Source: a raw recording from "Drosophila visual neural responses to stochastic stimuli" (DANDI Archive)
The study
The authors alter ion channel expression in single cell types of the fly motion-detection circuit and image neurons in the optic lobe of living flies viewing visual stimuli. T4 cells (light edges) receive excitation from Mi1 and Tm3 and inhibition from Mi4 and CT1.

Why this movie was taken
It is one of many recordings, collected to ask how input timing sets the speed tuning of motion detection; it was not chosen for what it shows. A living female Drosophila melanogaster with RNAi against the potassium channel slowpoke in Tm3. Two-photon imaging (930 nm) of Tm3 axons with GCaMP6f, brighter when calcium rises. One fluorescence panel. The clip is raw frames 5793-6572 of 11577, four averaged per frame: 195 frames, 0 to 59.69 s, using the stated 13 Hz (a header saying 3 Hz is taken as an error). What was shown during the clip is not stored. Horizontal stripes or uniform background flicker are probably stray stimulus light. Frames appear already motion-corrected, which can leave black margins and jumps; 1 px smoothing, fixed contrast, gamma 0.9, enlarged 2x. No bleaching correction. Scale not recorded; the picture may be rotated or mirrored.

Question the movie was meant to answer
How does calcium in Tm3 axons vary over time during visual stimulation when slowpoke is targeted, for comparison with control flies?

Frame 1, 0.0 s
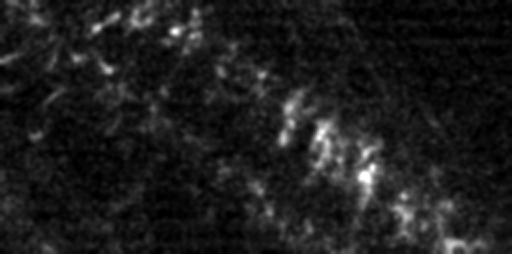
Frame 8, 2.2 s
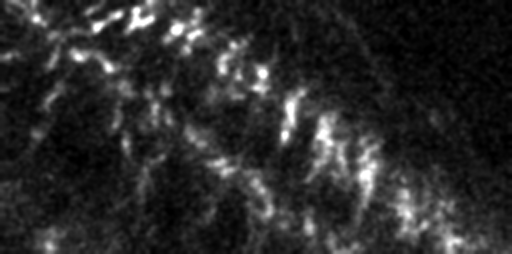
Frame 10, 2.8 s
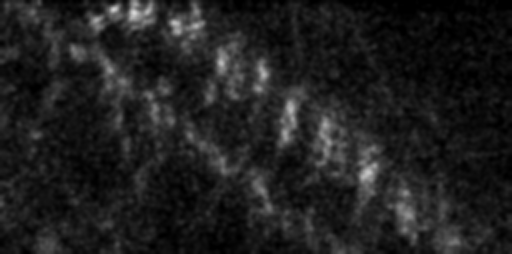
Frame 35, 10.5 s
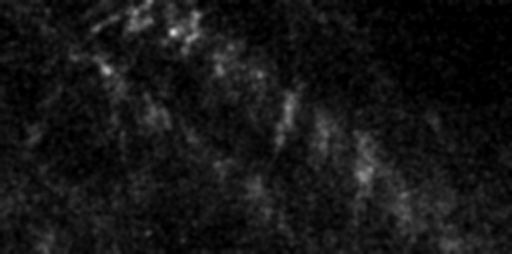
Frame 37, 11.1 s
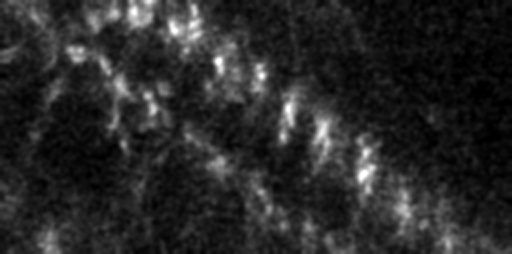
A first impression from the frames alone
Alternate cycles may differ: the first strong rise is late in cycles starting at 0, 20 and 40 s, early in those starting at 10, 30 and 50 s. The sheets show Tm3 arbors dim at 1.5, 20.3 and 40.9 s and strong at 2.2, 22.2-22.5 and 42.5-43.4 s, so the first strong rise comes about 2.2-2.5 s into these cycles. In the other three cycles the arbors are already strong at 11.1, 30.5 and 51.1 s, about 0.5-1.1 s in. From the notes, the late cycles also share later peaks near 3.4-3.7 s and 4.9-5.5 s of cycle time (3.4/4.9, 23.5/25.5, 43.4/45.5 s); the early cycles match each other less well. The notes describe only a ten-second rhythm. Inference: the stimulus may alternate between two conditions or reuse a fixed sequence every 20 s, which would give hidden repeats for measuring trial variability. Less likely, the circuit itself alternates through adaptation. Six cycles, pattern seen afterwards, and the bright lower arbors at 0.0 s do not fit neatly.

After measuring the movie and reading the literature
Late responses follow darker starts, not 20-second repeats
In one fly the first strong rise of Tm3 calcium really was later in three alternate cycles of six, but those three blocks tended to begin darker, and the stray display light shows no flicker sequence repeating every 20 seconds, so the alternation is most likely a chance run of random flicker.

What speaks against my reading comes first. The stimulus log and the rest of the recording are unavailable, so whether alternation continues over later cycles could not be tested. One of the two other testable flies (other2) also alternates in early activity, which my first draft missed. And early stray light in the main movie itself alternates, which an alternating stimulus would also give.

Seen. Tm3 neurons excite T4 motion detectors and respond to brightening. In this slowpoke-RNAi fly their axons are active for about 5 s of every 10 s, in step with the leaking display light. Signal early in each block is 65.9, 87.2, 64.2, 82.6, 67.8 and 86.4, so 6 of 6 cycles sort into alternate low and high. The pattern is thus measurable, but first-crossing latency separates fully at only 4 of 14 thresholds, and six cycles cannot give p below 0.1. Centroid and block mean do not alternate.

Tested. A sequence reused every 20 s should appear in the stray light, whose disjoint pixel sets agree at r = 0.92. In this movie 0 of 4 block pairs repeat (at most 0.30), while injected repeats give 0.67-0.96. Over five movies, 0 of 18 pairs reach the injected range (real at most 0.58). Hidden exact repeats every 20 s are therefore not supported.

Why then late and early? Late blocks tended to start darker: first 1.8 s of light 6.3, 7.5, 5.5 against 9.3, 9.0, 8.6. Over 18 blocks in three slo flies, early light tracks early calcium, pooled r = 0.71, p = 0.0015, strong in two flies and weak in the third (0.45, p = 0.19). Light history also improves held-out prediction in all three, though the gain in the main fly is small and individual late onsets were not reproduced. Rest-period coupling of 0.23-0.40 means some leak inflates these values. That light sets the latency is inferred; that the order is chance is inferred from one of the three flies lacking it and from whole-block light mean and SD not alternating in five of five movies. Two alternating stimulus conditions remain possible at about 10%.

Could processing have made it? Averaging four frames samples adjacent cycles half a frame apart, 0.15 s, too little for differences of 1-2 s; interpolated crossings keep them. Excerpting matters more: 60 s gives six cycles, where a chance run looks regular. Motion is present and not separately tested.

The claim covers three slo-RNAi flies; no control was testable, so nothing is said about slowpoke. The nearest opened paper, PMC10256145, images Tm3 terminals under luminance steps; nothing established here is new beyond it. The source paper could not be opened. Chance ordering of light-driven onsets: about 80%.

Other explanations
A. Same sequence reused every 20 s: 0 of 4 block pairs in main, 0 of 18 over five movies, positive control in each. About 2%. A spatial pattern repeating without any luminance change is not excluded.
B. Stimulus alternates between two conditions with fresh noise in each: for, early light in main (p = 0.1) and early arbor activity in main and other2; against, other3 shows neither, early light does not separate in other2, other3, other5 or other6 (p 0.3-0.9), and block mean and SD do not separate in any movie. About 10%.
C. Circuit alternation (adaptation over 10 s or more): for, alternation in 2 of 3 slo flies; against, absent in other3 and early light accounts for much of the block differences. No control fly was testable, so slo dependence is untested. About 3%.
D. Motion or focus: black margins at 51.7-52.6 s and blur show some movement; could alter single latencies. About 5%, untested separately.
E. Frame averaging: 10 s is 32.5 averaged frames and 20 s is 65, so adjacent cycles are sampled half a frame (0.15 s) apart. Interpolated crossings keep the 1-2 s differences; this only biases correlation towards 20 s.

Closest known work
Nearest opened: PMC10256145 (passages): GCaMP6f in Tm3 and Mi1 axon terminals, luminance steps and stochastic surrounds; same cell and sensor; shows Tm3 responds to luminance increase and that timing depends on visual context. Differs: local steps, no slowpoke RNAi, no alternate-cycle effect in passages read.
PMC8371135 (passages): ternary noise, Tm9/T5. PMC13211874 (passages): ternary noise, Mi1 and C2/C3. PMC11450186 (passages): 4 s epochs separated by 4 s mean luminance. None reports alternation in the passages read. PMC7003801 not available.
Left as new: nothing established; a light-driven Tm3 onset is expected.

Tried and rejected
First-draft statement that neither other slo fly alternates: withdrawn after a check. Fixed-threshold latency alone: too threshold-dependent, replaced by a sweep, three duration criteria and threshold-free measures. Single-lag stray-light correlation: some individual pairs are high by chance at other lags (main 10 s lag one pair 0.72; other movies 10 s up to 0.62, 30 s up to 0.66, 20 s up to 0.58), so all pairs are reported. Full cross-correlation between flies at any lag: forward maxima only modestly above reversed ones, not always. other4 (cac RNAi) shows about 4 s pulses then irregular activity, so it was left out of 10 s tests.

